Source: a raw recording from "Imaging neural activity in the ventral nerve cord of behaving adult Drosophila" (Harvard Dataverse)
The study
The authors open the dorsal thorax of adult Drosophila so that nerve cord and neck-connective neurons can be imaged by two-photon microscopy while the tethered fly moves its legs on a spherical treadmill.

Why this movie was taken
It is one whole trial of many, collected to assess the functional properties of DNa01, a pair of descending neurons whose axons project to leg neuromeres; it was not chosen for what it shows. Left: x-z cross-section of the neck connective; 0.208 µm/px horizontally, vertical is depth (scale unknown, spots elongated by the optics). Cyan is GCaMP6s (calcium), red is tdTomato (activity-independent), white is both. Cyan rising relative to red reports calcium; shifts or changes shared by both suggest tissue motion, which is not corrected. Spots are not individually identified, may include other axons, and the fly's left/right is unrecorded. Right: simultaneous infrared side view; computed yellow tint marks pixels that moved during that frame; black where video is missing (it covers 0.8-245.4 s). 300 frames, 0.821 s apart, each a smoothed mean of 2 scans with one behaviour snapshot, so steps and walking direction are not resolved. No air puff detected; no control group.

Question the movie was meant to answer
Does calcium in the imaged axons change over the trial, and how, if at all, do changes relate to the fly's movements and to each other?

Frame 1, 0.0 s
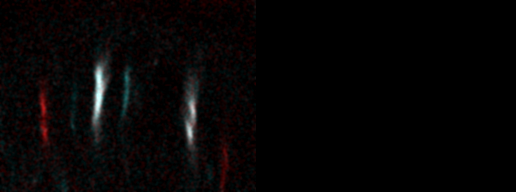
The neck connective carries axons between brain and ventral nerve cord, and here it is cut in cross-section in a living, tethered fly. DNa01 is a pair of descending neurons: their cell bodies sit in the brain, and each sends an axon through the neck to the leg neuromeres, where it can influence the circuits that move the legs. In recordings from walking flies, DNa01 firing predicts gentle, sustained steering (PMC12279373). When spikes travel down such an axon, calcium enters through voltage-gated channels and GCaMP6s brightens, then fades over a second or more, while tdTomato should stay constant. The trial asks whether each axon's calcium changes with movement, and whether the axons change together.

At this moment two strong profiles, roughly 19 µm apart, carry both markers and are the likeliest DNa01 pair, though this is not confirmed. One appears slightly richer in GCaMP6s, but expression differences could explain that as readily as activity. Thin GCaMP6s-dominated profiles flank that one, and tdTomato-dominated profiles lie farther out; these are probably other axons with unequal marker expression, or autofluorescent tissue. A single frame gives no baseline, and the behaviour video has not begun, so neither activity nor the fly's state can yet be judged.

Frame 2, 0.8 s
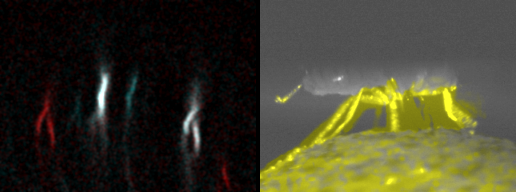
The fly is actively moving its legs on the ball as the behaviour view opens: motion is marked along several legs, in the space they swept through, and across the ball's surface, so the leg circuits are driving movement strong enough to turn the treadmill. This fits walking, but one snapshot cannot show gait or direction, nor whether the movement began before the video did.

The neck tissue is moving as well. Its profiles tilt and shift, and both one tdTomato-dominated profile and one of the strong double-labelled profiles now look forked. Axons cannot branch in under a second; because unlike profiles fork in the same way, displacement between the two averaged scans is the likeliest cause, probably from body or neck movement transmitted to the connective.

GCaMP6s shows no clear rise over tdTomato in either candidate DNa01 axon. The slightly GCaMP6s-rich one looks more balanced, but part of its core is saturated in this frame and the unsaturated remainder keeps essentially the same balance, so its calcium has not visibly fallen. There is still no resting baseline for comparison.

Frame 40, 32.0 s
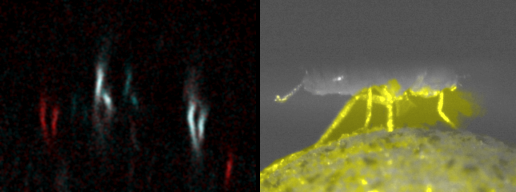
The fly keeps moving its legs and turning the ball at every sampled moment, so its leg circuits seem to be in a sustained active state, probably walking, though pauses between samples could be missed. The connective keeps being displaced too: double-labelled, GCaMP6s-dominated and tdTomato-dominated profiles all split or kink in similar ways, which strengthens the reading of tissue motion rather than branching axons.

Against that motion, the two candidate DNa01 axons change balance differently. The one without close GCaMP6s-rich neighbours becomes richer in GCaMP6s by 5.7 s and stays so at 8–9 s, when its partner dips just below balance. It is more neutral near 20–22 s, and is GCaMP6s-rich again at 27 and 32 s. Its partner is close to balance at 21–27 s, then regains GCaMP6s by 32 s. Displacement alone should affect both markers together, so modest, partly independent calcium changes are plausible, perhaps reflecting uneven descending drive. Saturated profiles could still distort the balance, and because leg movement never stops, none of these shifts can be tied to it or to turning.

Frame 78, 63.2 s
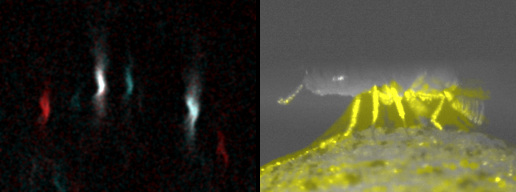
The two candidate DNa01 axons appear to trade calcium balance late in this interval, while the fly's legs stay active throughout. Both axons look mildly GCaMP6s-rich at 52.5 s. At 58.3 s the axon beside the thin GCaMP6s-dominated profile keeps that bias while its partner is nearly neutral; by 63.2 s this has reversed. Both axons are single profiles at these two times, so forking is a weaker explanation, and the thin neighbour barely changes, which argues against a general shift between channels. Alternating drive to the two axons, as uneven left-right commands might produce, is plausible. Saturation and sampling of different depths remain alternatives, and one reversal is not a pattern.

At 63.2 s a leg at one end of the body sweeps clear of the ball, and less of the ball's surface is marked as moving. The fly may be changing how it moves, perhaps slowing or reaching, but one snapshot cannot link this to the calcium reversal or to turning.

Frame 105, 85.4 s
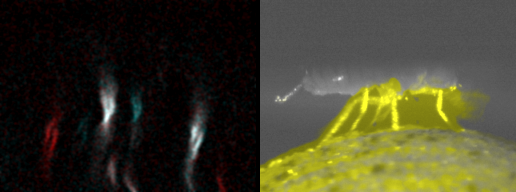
The fly stops: from 66.5 to 68.1 s its legs stand planted and the ball is still, the first pause in leg movement of the trial. Both candidate DNa01 axons lose GCaMP6s together, from near or above balance just before the stop to a clear tdTomato lean by 69.0 s. This is what lower calcium during reduced descending drive would look like, with GCaMP6s decaying over seconds.

Vigorous movement has resumed by 69.8 s, yet both axons still lean toward tdTomato. The axon without close GCaMP6s-rich neighbours is back at balance by 71.4 s; its partner takes until about 74 s. At 75.5–76.4 s the fly nearly halts the ball and moves a leg in the air. The axon beside the thin GCaMP6s-dominated profile then falls well toward tdTomato by 77.2 s and recovers only slowly, whereas its partner barely dips and stays GCaMP6s-rich; by 85.4 s they are nearly matched. The same behaviour therefore does not set calcium equally in both axons; each probably receives partly separate commands, though turning is untested.

Deeper double-labelled profiles come in and out of view, as they did before the stop, probably through tissue displacement, so altered sampling remains an alternative for small differences.

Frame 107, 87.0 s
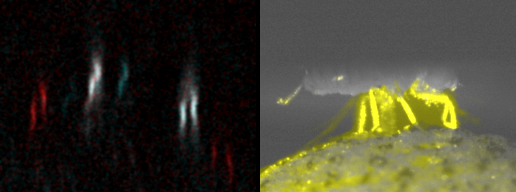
The neck connective is pulled sharply sideways while the fly keeps stepping on the ball. At 86.2 s both candidate DNa01 axons and the outer tdTomato-dominated profile each appear as two copies, roughly 3–5 µm apart; by 87.0 s most offsets have shrunk to about 2 µm. Doubling across unlike profiles strongly supports displacement between the averaged scans, not branching axons. The pull probably comes from neck, thorax or leg effort, and its two-scan size is a reminder that sampling depth can shift too: the deeper double-labelled profiles visible at 85.4 s have largely faded.

Against this, calcium changes little that can be trusted. At 87.0 s the axon without close GCaMP6s-rich neighbours is slightly GCaMP6s-rich in both copies, whereas its partner is nearer neutral. A modest calcium difference is plausible, but the motion prevents a firm reading.

Less of the ball is marked as moving by 87.0 s, so the fly may be slowing or shifting its stepping, without any clear matching calcium change.

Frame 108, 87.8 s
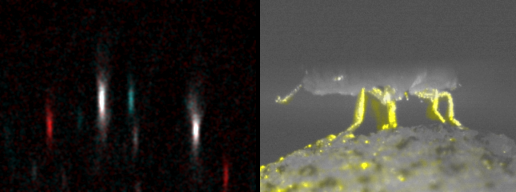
The fly's movement eases and its neck connective steadies. Its legs are still marked as moving, but they sweep much less space and little of the ball's surface is moving, so the leg circuits are probably driving slower or smaller movements, short of the full stop at 67.3 s.

Both candidate DNa01 axons and the outer tdTomato-dominated profiles merge from paired copies into single ones, as expected if the tissue held nearly the same place during both averaged scans. The tissue has settled close to one of its two earlier positions. Deeper double-labelled profiles reappear as it does so, supporting the view that displacement, not activity, brings them into view.

The axon without close GCaMP6s-rich neighbours loses its slight GCaMP6s lean, and both axons now look nearly balanced. Falling calcium as movement eases is possible, but the change is small, GCaMP6s decays slowly relative to this interval, and the merged profiles are bright enough for saturation to hide a difference.

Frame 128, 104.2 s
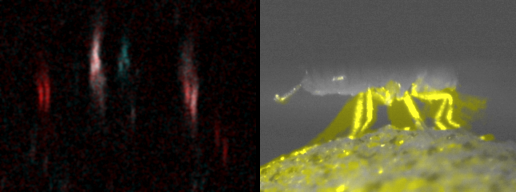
The fly now alternates stops of several seconds with stepping, and calcium in both candidate DNa01 axons follows. It holds one stance from 88.7 to 93.6 s, steps for only about two seconds (94.4–96.1 s), is planted in a new stance by 96.9 s and holds it until 103.4 s, then is moving again at 104.2 s.

Both axons lose GCaMP6s relative to tdTomato together during the first stop, their ratio falling from near balance to about a third of that in roughly four seconds, the deepest shared fall so far. The short stepping bout restores only part of it: both peak still leaning toward tdTomato at 96.9 s, then decline again through the second stop. The thin GCaMP6s-dominated neighbour and the outer tdTomato-dominated profile keep their biases, arguing against a general channel shift. A shared drop in descending drive during pauses is therefore better supported than in the first pause near 67 s, though correlation does not show that these axons start walking.

The axon beside that neighbour declines more slowly in the second stop, so it is still ahead of its partner when movement restarts at 104.2 s; some independent drive remains plausible. Tissue motion adds uncertainty, since profiles tilt even while the legs are planted at 93.6 s.

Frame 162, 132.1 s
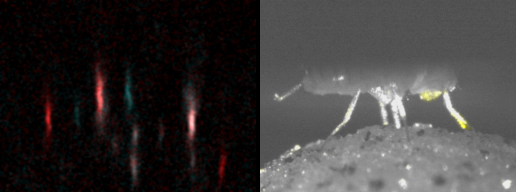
A bout of stepping lasting about twenty seconds is accompanied by a large shared calcium rise in the candidate DNa01 axons, and both lose it over the stops that follow. Both lean toward tdTomato at 104.2 s and move toward balance by 109.2 s. At 113.3 s, when legs and ball move strongly, the axon beside the thin GCaMP6s-dominated neighbour is GCaMP6s-rich and its partner has reached balance; both are GCaMP6s-rich by 116.6 s. The outer profiles stay tdTomato-dominated, so motion or a general channel shift explains the rise poorly. Within the bout the lead changes: the partner is ahead at 119.0 s, the axon beside the neighbour at 122–124 s.

The fly then stands still at 124.8–126.4 s, and the axon beside the neighbour falls far toward tdTomato while its partner slips only slightly. A burst of movement at 127.3–128.1 s lifts the partner back to balance or above but leaves the first axon low. From 128.9 to 131.4 s legs at one end of the body work in the air over a nearly still ball, and both axons decline; by 132.1 s the legs are planted, apart from slight motion at one foot and the body's underside, and both lean toward tdTomato.

This strengthens the link with movement state and shows drive that is shared but unequal; causation and turning remain untested.

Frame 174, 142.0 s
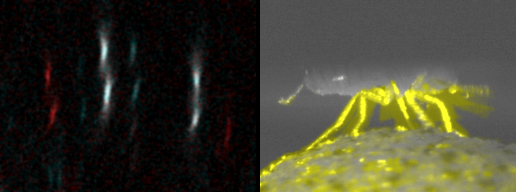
The fly leaves its stop and enters vigorous, sustained leg movement, and calcium climbs in both candidate DNa01 axons over the next several seconds. At 133.8 s it is still planted except for small foot and underside movements, and both axons lean toward tdTomato, so such minor adjustments bring no visible rise. By 135.4 s legs and ball are moving strongly, yet every displaced copy of both axons still leans toward tdTomato. The axon beside the thin GCaMP6s-dominated neighbour reaches near balance at 137.1 s and is GCaMP6s-rich by 138.7 s; its partner follows, and both are clearly GCaMP6s-rich at 140.3 and 142.0 s. The outer profiles stay tdTomato-dominated, arguing against a channel-wide shift.

This repeats the shared link with movement. The delay may reflect GCaMP6s's slow build-up or drive that strengthens after movement starts; it cannot show which comes first. The axon that lagged at 118.2 s now leads, so neither axon consistently leads, as expected if descending drive is shared but variably unequal. Turning remains untested.

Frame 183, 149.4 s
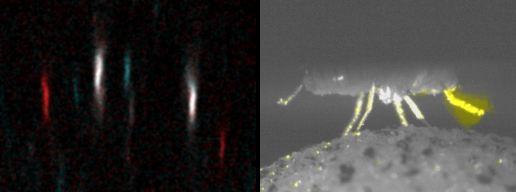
The fly twice interrupts its whole-body stepping with single-leg movement, and calcium in the candidate DNa01 axons appears to follow the stepping rather than leg motion as such. At 142.8 and 149.4 s one leg sweeps through the air at one end of the body while the other visible legs stay nearly planted and the ball is almost still; this could be reaching, searching or grooming.

Both axons lose much of their GCaMP6s bias at 142.8 s. Vigorous stepping is back by 144.4 s, when the axon beside the thin GCaMP6s-dominated neighbour leans toward tdTomato in both displaced copies while its partner is GCaMP6s-rich. The lagging axon recovers, and both are GCaMP6s-rich by 147.7 s, then drop together to balance or a slight tdTomato lean at 149.4 s. The thin neighbour keeps its bias, arguing against a channel-wide shift.

Descending drive therefore probably accompanies coordinated, ball-turning movement and is unequal when stepping resumes. Two brief episodes, slow GCaMP6s decay and possible saturation keep this tentative.

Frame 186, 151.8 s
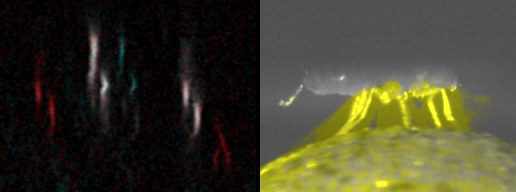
The fly lowers its extended leg, then restarts whole-body stepping before calcium has clearly recovered in the candidate DNa01 axons. At 150.2 s that leg is back near the ball and only its end still moves, while the ball is still. By 151.0 s several legs swing strongly, and by 151.8 s the ball's surface is moving broadly.

Both axons lean toward tdTomato at 150.2 s, continuing the fall seen at 149.4 s, and mostly keep that lean at 151.0 s. At 151.8 s one displaced copy of the axon beside the thin GCaMP6s-dominated neighbour is slightly GCaMP6s-rich, but its other copy and both copies of its partner still lean toward tdTomato. If the copies come from successive scans, calcium may be starting to rise in that axon, though a different sampled depth could look the same.

The lag resembles the restart at 135.4 s. Slow GCaMP6s build-up, or drive that strengthens after stepping begins, could explain it, so the order of command and movement remains unresolved.

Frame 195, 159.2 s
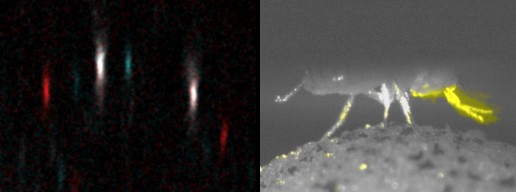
The fly steps vigorously through 157.6 s, and both candidate DNa01 axons gain calcium together only after a brief divergence. At 152.7 s the axon beside the thin GCaMP6s-dominated neighbour keeps a slight GCaMP6s lean in one displaced copy, but at 154.3 s both its copies lean toward tdTomato while both copies of its partner are GCaMP6s-rich. Both axons are GCaMP6s-rich by 156.8 s and remain so at 157.6 s. This resembles the uneven restart at 144.4 s, so descending drive is probably shared but unequal; the split cannot be tied to turning.

By 159.2 s the ball is still and most legs are planted, while what looks like a pair of legs moves in the air at one end of the body, perhaps grooming. Both axons fall toward balance or a slight tdTomato lean, and the thin neighbour keeps its bias. Like the earlier airborne-leg episodes, this strengthens the link to ball-turning stepping over leg motion as such, although the bright single profiles may be saturated.

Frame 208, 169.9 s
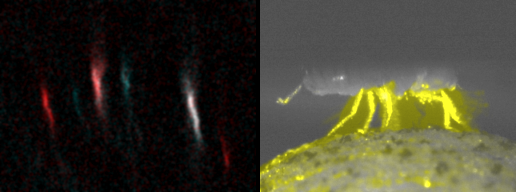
The fly keeps its other legs planted while the airborne legs work for several more seconds, and both candidate DNa01 axons lose calcium through that activity. The legs stay extended at 160.9 s, sweep up toward the body at 162.5 s, probably grooming or searching, and are lowered and planted by 166.6 s; the ball stays still throughout. Both axons lean clearly toward tdTomato from 160.9 to 166.6 s, while the thin GCaMP6s-dominated neighbour keeps its bias. Because this episode outlasts much of GCaMP6s's decay, it better separates airborne leg movement from the ball-turning stepping that accompanies high calcium.

Stepping restarts by 168.3 s with both axons still low. At 169.9 s the axon without close GCaMP6s-rich neighbours has recovered to near balance, but its partner still leans toward tdTomato. Delayed, unequal recovery has now followed several restarts, consistent with shared drive plus a separate component for each axon, perhaps related to steering, which this view cannot test. Tissue displacement also tilts the profiles, so some sampling error remains possible.

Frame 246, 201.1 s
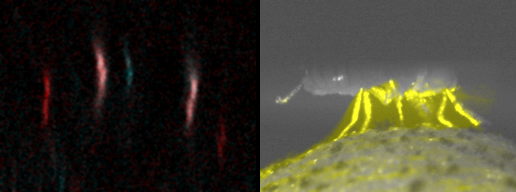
The two candidate DNa01 axons part company as the fly resumes walking, then load with calcium together and lose it when the fly stops. From 170.8 to 176.5 s the axon without close GCaMP6s-rich neighbours is GCaMP6s-rich, while the axon beside the thin GCaMP6s-dominated neighbour lags, peaks short of balance near 173 s and falls back around 174.8–176.5 s. At 174.8 s a single leg swings in the air over a nearly still ball. This is the largest sustained gap between the axons so far; the outer profile keeps its bias, so a partly separate drive to each axon is likely.

Stepping is strong again by 176.5 s, and both axons are near balance or GCaMP6s-rich from 179 to 190.4 s, including at 185.5 s, when the ball blurs with fast motion. A brief halt at 192.9 s lowers the axon beside the neighbour more than its partner, and a short bout to 196.2 s brings only the partner back to a GCaMP6s lean.

The fly then stops from 197.0 to 200.3 s, first moving a leg in the air and then fully planted, and both axons fall to a tdTomato lean. At 201.1 s legs and ball have only just begun moving again, so the low calcium then is what remains from the stop; it is not evidence of low calcium during sustained stepping.

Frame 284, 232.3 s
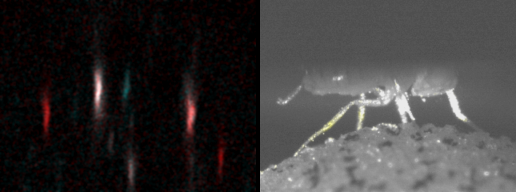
The fly alternates short stepping bouts with stops, and the two candidate DNa01 axons repeatedly separate before both fall. After the restart at 201.1 s stepping is broken by halts at 204.4 and 206.9 s. The axon without close GCaMP6s-rich neighbours climbs to balance or slightly above by 208.5 s, while its partner falls to less than half that ratio in both displaced copies. A stop at 211.8–213.5 s lowers both. During stepping at 214–220 s the same axon leads at first, then the two converge just below balance, and both fall in the stop at 221.7–224.1 s.

The clearest reversal comes in one bout from 225.0 to 229.1 s. The axon without close neighbours recovers first, nearing balance at 226.6 s, then drops toward tdTomato by 228.2 s while the fly is still stepping; over the same seconds its partner rises to balance. Every displaced copy agrees at 229.1 s, and the outer profile keeps its bias, so opposite calcium changes in the two axons are better supported here than by motion or a channel shift. The fly stops at 229.9 s, and both decline; by 232.3 s the axon without close neighbours leans clearly toward tdTomato, its partner less so because it started the stop with more calcium. In other recordings the difference in firing between left and right DNa01 tracks rotation (PMC12279373), so the exchange could reflect a change in steering, which this view cannot test.

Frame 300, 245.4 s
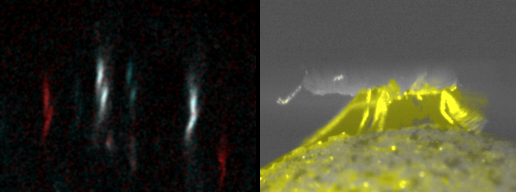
The fly ends a long stand with vigorous stepping, and calcium rises in both candidate DNa01 axons one after the other. The legs hold one stance from 232.3 to 236.4 s, and both axons settle to a clear tdTomato lean; the axon beside the thin GCaMP6s-dominated neighbour reaches it later, as staggered calcium decay would predict.

By 238.8 s legs and ball are moving strongly. That axon is already near balance, while both displaced copies of its partner still lean toward tdTomato. It is GCaMP6s-rich at 241.3 s with its partner approaching balance, and both are GCaMP6s-rich by 245.4 s. The outer profiles stay tdTomato-dominated, so neither displacement nor a channel-wide shift explains the rise well.

Across the trial, calcium usually follows ball-turning stepping, with a lag after restarts and a variable leading axon. Shared walking-related drive plus a separate component for each axon fits best, but cell identity, causation and any steering role remain unproven.

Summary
DNa01 descending neurons carry brain commands through the neck to leg neuromeres. Spiking admits calcium, brightening GCaMP6s while tdTomato stays a reference. Two strong double-labelled profiles, 19 µm apart, are the likeliest DNa01 pair.

The fly moved its legs at every sampled moment until it stopped at 66.5 s; both axons were mostly GCaMP6s-rich until then, with small, partly opposite shifts, and fell together during the stop. From 88.7 s it alternated stops and stepping. Both axons fell in the stops at 88.7–93.6, 96.9–103.4, 129.7–134.6, 159.3–167.5, 197.0–200.3 and 229.9–236.4 s, and rose again with stepping, most clearly by 116.6, 140.3, 156.8, 180–190 and 245.4 s. The neck connective often shifted, doubling profiles by up to about 5 µm.

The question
The movie answers much of it. Calcium very probably changes in both candidate axons: the GCaMP6s/tdTomato ratio is roughly twice as high during ball-turning movement as during stands, while the outer tdTomato-dominated profile stays flat and the thin GCaMP6s-dominated one keeps its bias. In each axon the ratio follows ball motion closely, best at a delay of 0.8–1.6 s (correlation about 0.8), and two other trials of this fly show the same. Calcium that looks low during movement (135.4, 201.1 s) falls just after restarts. The axons share most of this change but separate for seconds, as at 125–135, 168–177, 205–212 and 228–243 s. Shared walking-related drive plus a separate component fits. Motion, saturation, slow GCaMP6s decay and uncertain identity limit this; causation and turning cannot be judged.

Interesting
First, calcium falls while one or two legs move in the air over a still ball (128.9–131.4 and 159.2–163 s; shorter cases near 76, 142.8 and 149.4 s, and unevenly at 174.8 s). Descending drive may accompany coordinated stepping rather than any leg use; in population recordings most descending neurons encode walking and fewer encode grooming (PMC9605690). I am moderately confident; scoring many grooming and walking bouts against motion-corrected ratios would test it.

Second, calcium trails restarts by one to several seconds, and either axon may recover first (the one without close GCaMP6s-rich neighbours at 69.8, 104.2, 168.3 and 225.0 s; the other at 135.4 and 237.3 s). The shared delay could be indicator build-up; the changing order could not. I am fairly sure of the delay, unsure of its cause. Faster imaging with ball rotation, electrical recording, and silencing one axon would help.

Third, the axons sometimes move in opposite directions while the fly keeps stepping, most clearly at 226.6–229.1 s, when one drops as the other reaches balance. Elsewhere the difference between left and right DNa01 firing tracks rotation (PMC12279373), so these exchanges may be steering. Confidence is moderate that the exchange is real, low that it is steering; ball rotation measured in this trial would decide. The deeper double-labelled profiles, when in view, keep nearly the same balance whether the fly moves or stands, so they give no sign of this activity.

